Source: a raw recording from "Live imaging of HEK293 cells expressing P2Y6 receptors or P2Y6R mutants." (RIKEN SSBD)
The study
The authors examine redox regulation and internalization of P2Y6, a Gq-coupled receptor for UDP. This series films live HEK293 cells expressing single cysteine-to-serine P2Y6 mutants, one field per mutant, treated with UDP.

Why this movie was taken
It is the C177S recording, inferred to test whether this mutant signals. The single channel is inferred to be a cytosolic calcium indicator (probably Fura-2 at 340 nm, not a ratio), brighter with more calcium; it is not a receptor label. Left: grey fluorescence, fixed contrast. Right: the same field as smoothed change from the mean of frames 8-17: dark grey none, red +25%, orange +50%, yellow +75%, white +100% or more, blue -35%, light blue -70%; areas dim at baseline are black. 49 frames, 10 s apart (archive value), 0 to 8 min. UDP dose and time are unrecorded; addition near 3 min (frames 18-19) is inferred. Bleaching and motion are uncorrected: dye fading can read blue, and movement can give paired red and blue edges. Which cells carry the receptor, and the scale, are unknown; there is no wild-type or empty-vector control.

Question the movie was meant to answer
Does the fluorescence of cells expressing C177S P2Y6 change after UDP, and if so when, in which cells, in which direction and for how long?

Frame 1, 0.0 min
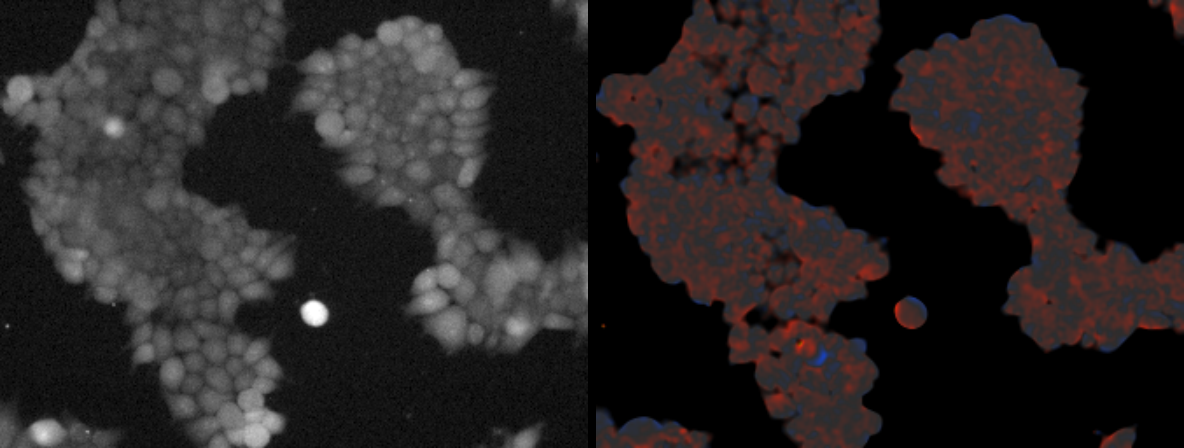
These are HEK293 cells, growing as tightly packed epithelial-like islands and expressing, in an unknown fraction of them, P2Y6 with cysteine 177 replaced by serine. In the working receptor, UDP binding activates Gq and phospholipase Cβ, which makes IP3. IP3 opens its receptors on the endoplasmic reticulum and calcium floods the cytosol within seconds. Entry across the plasma membrane can prolong the rise, while SERCA and plasma-membrane pumps bring it down. Cys177 probably lies in the second extracellular loop and forms the conserved disulfide with the top of helix 3, so its loss could impair folding, surface delivery or UDP binding. The experiment asks whether calcium still rises.

For now the cells appear to be at rest, before the inferred UDP addition. The calcium dye fills them fairly evenly, and no cell or group stands out with a large rise. The faint, scattered excess over the later baseline spans all islands, which fits slight dye fading better than signalling. One small patch in the lower island has neighbouring gains and losses, either cell movement or a spontaneous calcium difference. The isolated, very bright round cell is probably detached or unhealthy; its brightness may reflect thickness and dye load rather than high calcium.

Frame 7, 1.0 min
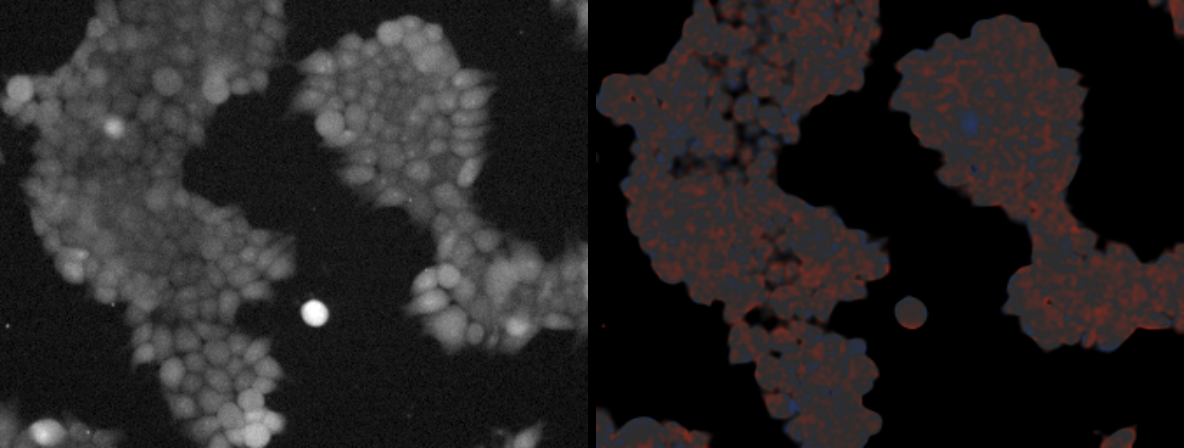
The cells stay at rest through the first minute: no cell fires a calcium transient and no wave crosses an island. Cytosolic calcium is probably being held low by pumps that balance the leak from stores and across the plasma membrane. Any nucleotide the cells release themselves is not triggering visible spikes, although 10 s sampling could miss very brief ones. This quiet background will make a later response easier to recognise.

The faint excess over baseline thins gradually in all islands, and even in the isolated round cell, which supports slow dye fading, though a small shared settling of calcium is not excluded. In the lower island, the neighbouring gain and loss, each about 15% at the start, fade together over 40-50 s, favouring a small cell shift or shape change over a calcium spike. One cell inside the compact right-hand island stays some 6-10% below its later baseline, perhaps because its calcium, thickness or position changes afterward.

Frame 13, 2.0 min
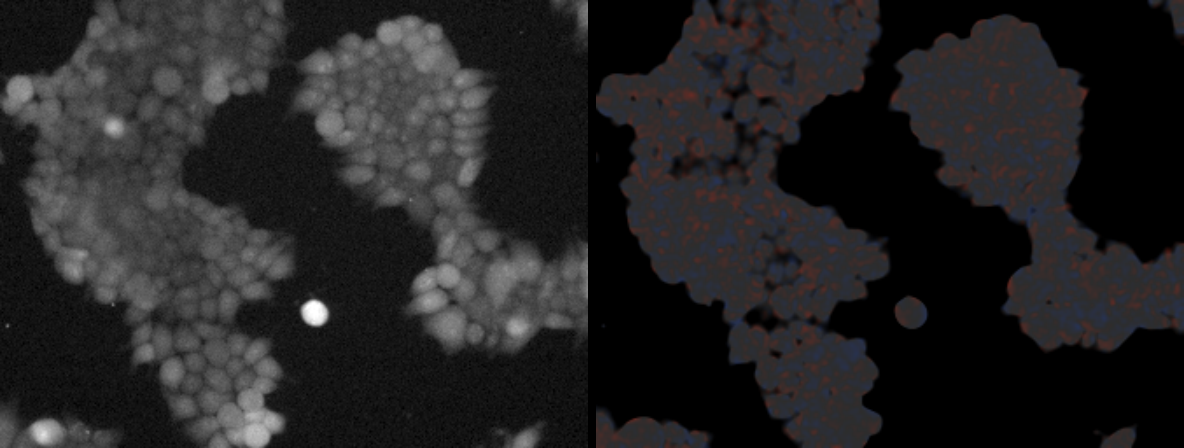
The cells remain at rest, with no calcium spike or spreading wave in any island. The faint general excess fades to about the baseline level by 1.8-2.0 min, but that reference is averaged over roughly 1.2-2.7 min, so the match is partly built in and doesn't show that calcium has newly settled. The same slow decline across all islands still fits dye fading best.

The low cell inside the compact right-hand island stays below baseline to about 1.3 min, then matches its neighbours by about 1.7 min. It has brightened by some 6-8% and held its new level without a spike. A small change in its shape or position is as likely as a modest calcium rise, and no neighbour follows it, so nothing suggests signalling between cells.

If C177S has any activity without ligand, it isn't producing visible calcium oscillations here, though a steady shift in resting calcium would go unseen without a control.

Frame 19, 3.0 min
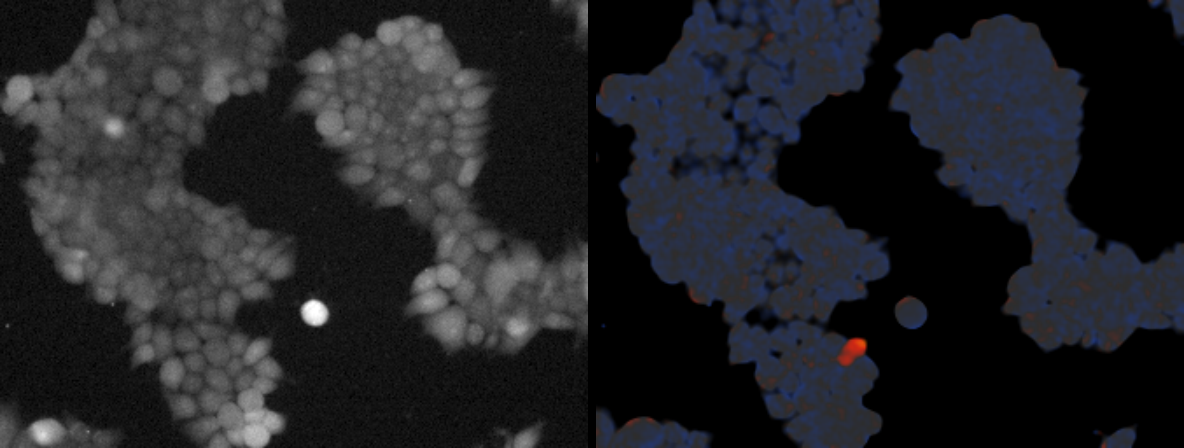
One elongated cell at the free edge of the lower island begins a calcium rise at about 2.5 min, before the inferred UDP addition. Averaged over the cell, the dye is up 13% at 2.5 min, 16% at 2.7 min and 26% at 3.0 min, and the raised area, including its inner end, lies within this one cell's outline. The start probably reflects spontaneous store release or locally released nucleotide, so it isn't clear evidence that C177S responds to UDP; because the last step coincides with the addition, a small UDP contribution to the peak cannot be excluded. The formerly low cell in the compact right-hand island also rises by 6-7% from 2.2 to 2.5 min and settles by 2.7 min, possibly a small spontaneous transient.

At 2.8 min every island and the lone round cell show gain along one side and loss along the other: the whole field has shifted by a small fraction of a cell, probably during solution addition, and it realigns by 3.0 min. Nearly all cells then look slightly dimmer, but the cell-free medium drops by about 9% at the same moment; once that is removed, the cells only continue their slow fade. No general calcium rise has begun. In four other cysteine-mutant fields of this series, a fifth to two fifths of the cell area lights up at exactly this time.

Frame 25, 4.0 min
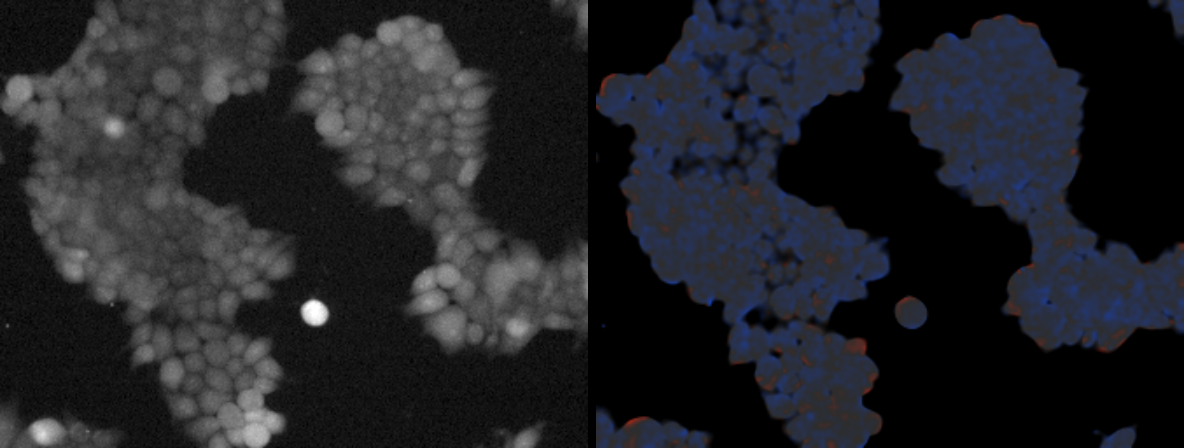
The single edge cell in the lower island is clearing its calcium, and no other group of cells joins it. Relative to its neighbours, its signal falls from 26% at 3.0 min to half that by about 3.7 min and to roughly 10% at 4.0 min; the inner end falls faster but is still slightly raised. A fall over about a minute fits SERCA and plasma-membrane pumps gradually outpacing release or entry. Nothing spreads to adjoining cells, so this remains an isolated event that began before the presumed UDP addition. The flickering cell in the compact right-hand island brightens again by about 7% near 3.8 min and falls back, much as it did before the addition, so this looks spontaneous.

A functional Gq-coupled receptor usually raises calcium within tens of seconds of agonist, and the other cysteine mutants in this series do so within one frame of 3.0 min. These cells show no such response, which would fit C177S being absent from the surface, unable to bind UDP or unable to activate Gq. Low expression or solution lacking active UDP could look the same. The rest of the cells dim slightly together, as dye fading would produce.

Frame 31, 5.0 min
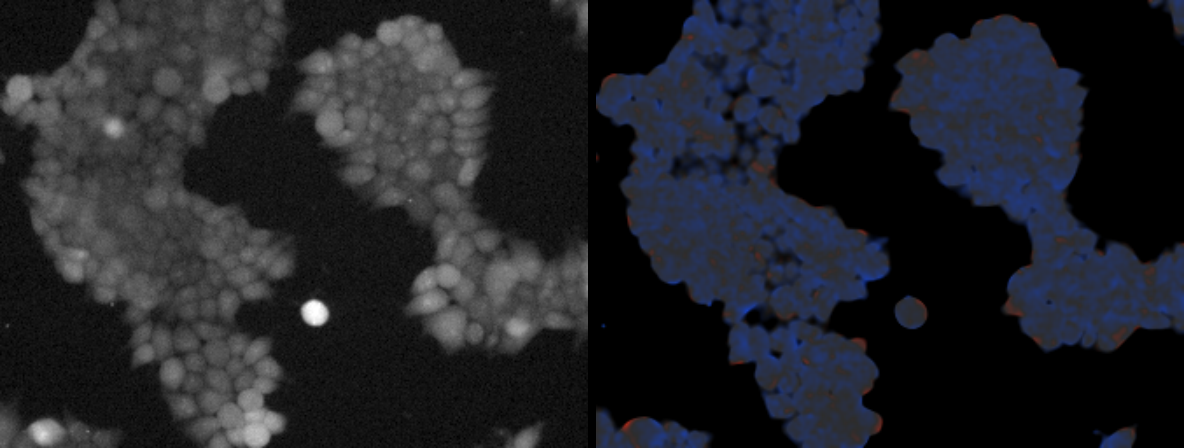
The cells remain unresponsive about two minutes after the presumed UDP addition. No cell starts a sustained calcium rise, and nothing spreads through any island. The edge cell in the lower island is down to about a fifth of its peak by 4.7-5.0 min; its inner end matches its neighbours, while its outer margin stays faintly raised, partly like the rims left by field drift elsewhere. It has therefore nearly returned to resting calcium without firing again.

Receptor desensitisation alone is a poor explanation for this silence, because it normally follows an initial calcium peak and no general peak was seen. A block earlier in the pathway, with C177S failing to reach the surface, bind UDP or engage Gq, fits better. Four sibling mutants filmed the same way still hold calcium up in about 10-20% of their cell area at this time after a sharp peak, so HEK293 cells in this assay can respond; low expression or inactive UDP in this dish remains possible.

The islands dim slightly further together, as expected from dye fading. A faint gain among dim cells at the inner bend of the large island at 5.0 min is too weak and brief to count as a response.

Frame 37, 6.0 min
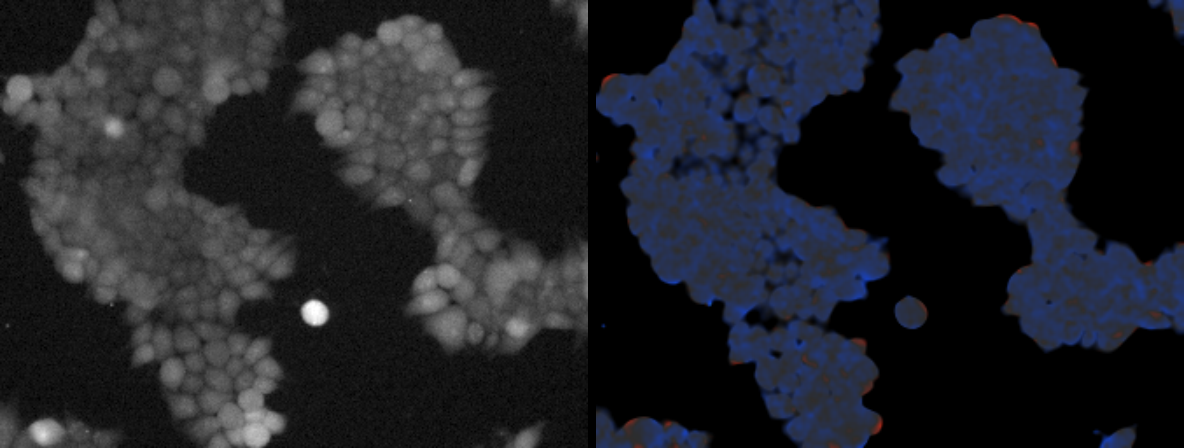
The cells remain silent about three minutes after the presumed UDP addition: none starts a transient, no wave crosses an island, and the edge cell that fired earlier doesn't fire again. This extends the negative result to slow responses. A weakly coupled receptor can raise calcium late, or in scattered oscillating cells, as IP3 builds up gradually, but neither pattern appears. A small rise could still be hidden beneath the shared dimming, which probably reflects continued dye fading.

The weak gain among dim cells at the inner bend of the large island flickers between frames, so noise is likelier than calcium signalling. A patch beside the small bright cell in that island's upper part has stood 4-7% above its neighbours since about 3.7 min. It is most obvious from 5.0 to 5.7 min, then blends into the general fading without losing much of that lead. A slow step of this size without a peak or spread suggests a change in cell thickness, position or focus rather than a calcium transient. Thin gains along matching upper margins fit field drift.

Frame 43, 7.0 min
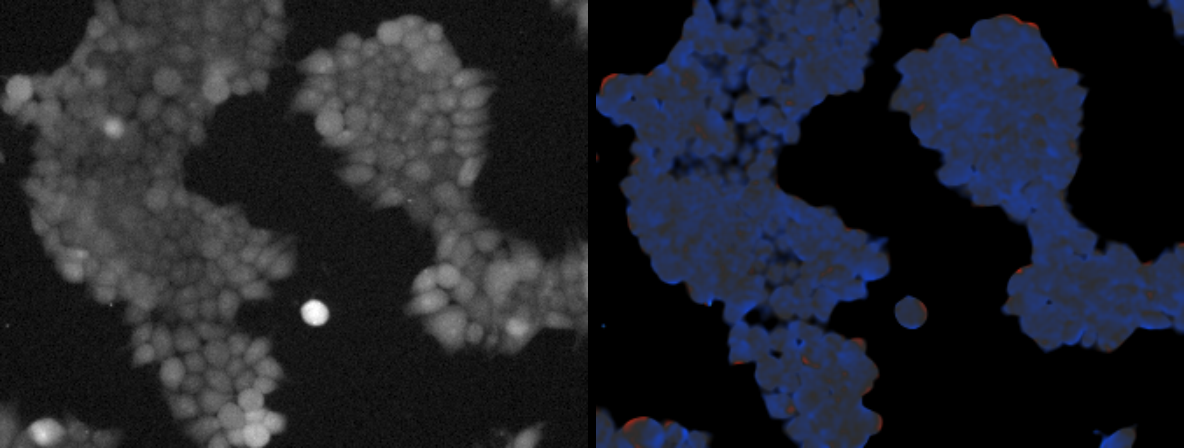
The cells remain unresponsive about four minutes after the presumed UDP addition: none starts a sustained calcium rise, and the earlier edge cell in the lower island stays quiet. The small flickering cell in the compact right-hand island brightens again at 6.7-6.8 min, by about 6% over its level just before and after. Its earlier flickers, before and after the addition, were as small and equally confined to it, so it probably reflects that cell's own activity or movement rather than UDP. A rounded cell in the upper part of the large island shows a faint gain at 6.2 min that is gone by 6.3 min. None builds or spreads.

The cells keep their shape and no individual cell abruptly loses its dye, so widespread membrane rupture or cell death doesn't explain the silence. Their slow, shared dimming, which includes the lone round cell, still fits bleaching or dye leak, although one wavelength cannot exclude a small fall in resting calcium. The longer silence makes a late response through C177S less likely. The prompt responses of the sibling mutants argue against a general failure of the assay, but poor expression or inactive UDP in this dish cannot be excluded.

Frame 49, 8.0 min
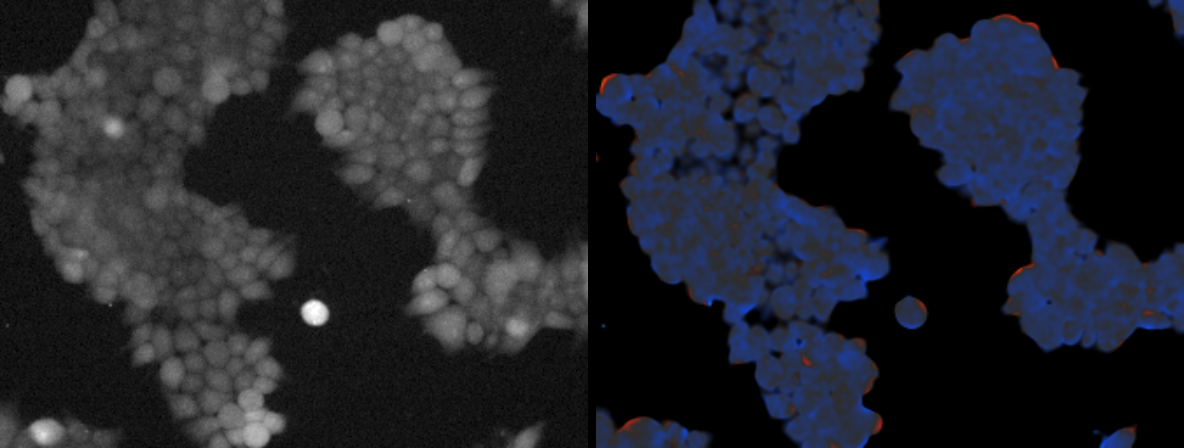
The cells end the recording still at rest, about five minutes after the presumed UDP addition, with no large transient and no travelling wave in any island. The flickering cell in the compact right-hand island dips by about 5% at 7.0-7.3 min and recovers by 7.5-7.7 min, still without a neighbour following. A speck smaller than a cell in the lower island, present since about 4 min, strengthens slowly but neither fills a cell nor spreads, so a small shape change or drift is likelier than calcium release. The thin gains along upper island margins also strengthen slightly, as expected from continued drift.

Overall, the only clear calcium rise was the one edge-cell transient, which began before the inferred addition, peaked at 3.0 min and lost most of its height within about two minutes. Sibling mutants responded at once, so the silence fits C177S failing to reach the surface, bind UDP or activate Gq, probably through loss of the conserved disulfide. In several peptide receptors, breaking that bond left surface expression largely intact but impaired G-protein signalling (PMC10419011), so trafficking need not be the fault. Showing the cause would need surface-expression data, a wild-type control and a positive stimulus such as carbachol, whose muscarinic receptors are native to HEK293 cells (PMC5702060).

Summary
In these HEK293 cells, UDP binding to working P2Y6 would activate Gq and phospholipase Cβ. IP3 would then release calcium from the endoplasmic reticulum, and pumps would clear it. Cys177 probably forms the conserved extracellular disulfide, so the C177S receptor may misfold, stay inside the cell, bind UDP poorly or fail to activate Gq.

The cells rested from 0 to about 2.2 min with no clear spikes, while a slight shared decline suggested dye fading. One cell in the compact right-hand island rose by 6-7% from 2.2 to 2.5 min, and it made similarly small flickers near 3.8 and 6.7-6.8 min. One elongated edge cell in the lower island began a clear calcium rise at 2.5 min, peaked at about 26% at 3.0 min, was halfway down by 3.7 min and held about a fifth of its peak by 5.0 min. The field shifted briefly at 2.8 min, probably during solution addition. At 3.0 min the cell-free medium dimmed by about 9%, while the cells only continued to fade. From then to 8.0 min no island produced a general rise or wave. Signal fell about 11% over the whole recording, and the rim signals fit drift.

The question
The cells show no detectable calcium increase attributable to UDP. The only clear transient, in one edge cell, began at 2.5 min, before the inferred addition, and had largely cleared by about 5 min; its last step up coincides with the addition, so a small contribution there cannot be excluded. Otherwise the fluorescence only declined slowly in nearly all cells, more like bleaching or dye leak than receptor signalling.

The movie answers partly. The lack of a general rise is clear in frames 19–49 (3.0–8.0 min), compared with frames 8–17. Four other cysteine mutants filmed the same way (C119S, C148S, C159S, C220S) brighten sharply at 3.0 min in about 22-39% of their cell area; here only the edge cell, about 0.3%, is raised. The same dimming of the medium at 3.0 min in all five fields supports that solution was added here too. The cause of the silence is not shown: C177S may be inactive, but UDP activity in this dish, receptor expression and these cells' own ability to respond are unverified. Small changes or spikes shorter than 10 s could be missed.

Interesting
1. The edge cell's rise stayed within one cell. It may be spontaneous store release with weak coupling between cells. I am confident that it was isolated, but unsure of its cause. Faster imaging with apyrase, a phospholipase C inhibitor or a gap-junction blocker would test this.

2. The probable fluid disturbance at 2.8 min triggered no calcium wave. Cells elsewhere can release ATP when disturbed and sense it through native P2Y receptors, so here release may be small or the cells poorly responsive. If the siblings received the same addition, disturbance alone is unlikely to explain their responses. Confidence is low to moderate. Buffer-only addition, then ATP, with a luciferase assay for released ATP, would separate these.

3. C177S is silent where four other mutants respond. Loss of the conserved disulfide is the likeliest reason, though one field cannot exclude poor expression. In several peptide receptors, removing this bond mostly spared surface expression but impaired G-protein signalling, and in one of them also ligand binding (PMC10419011), so the receptor could sit at the surface and still be deaf to UDP. Confidence is moderate. Surface labelling, UDP binding and a dose series reaching high UDP would separate these.

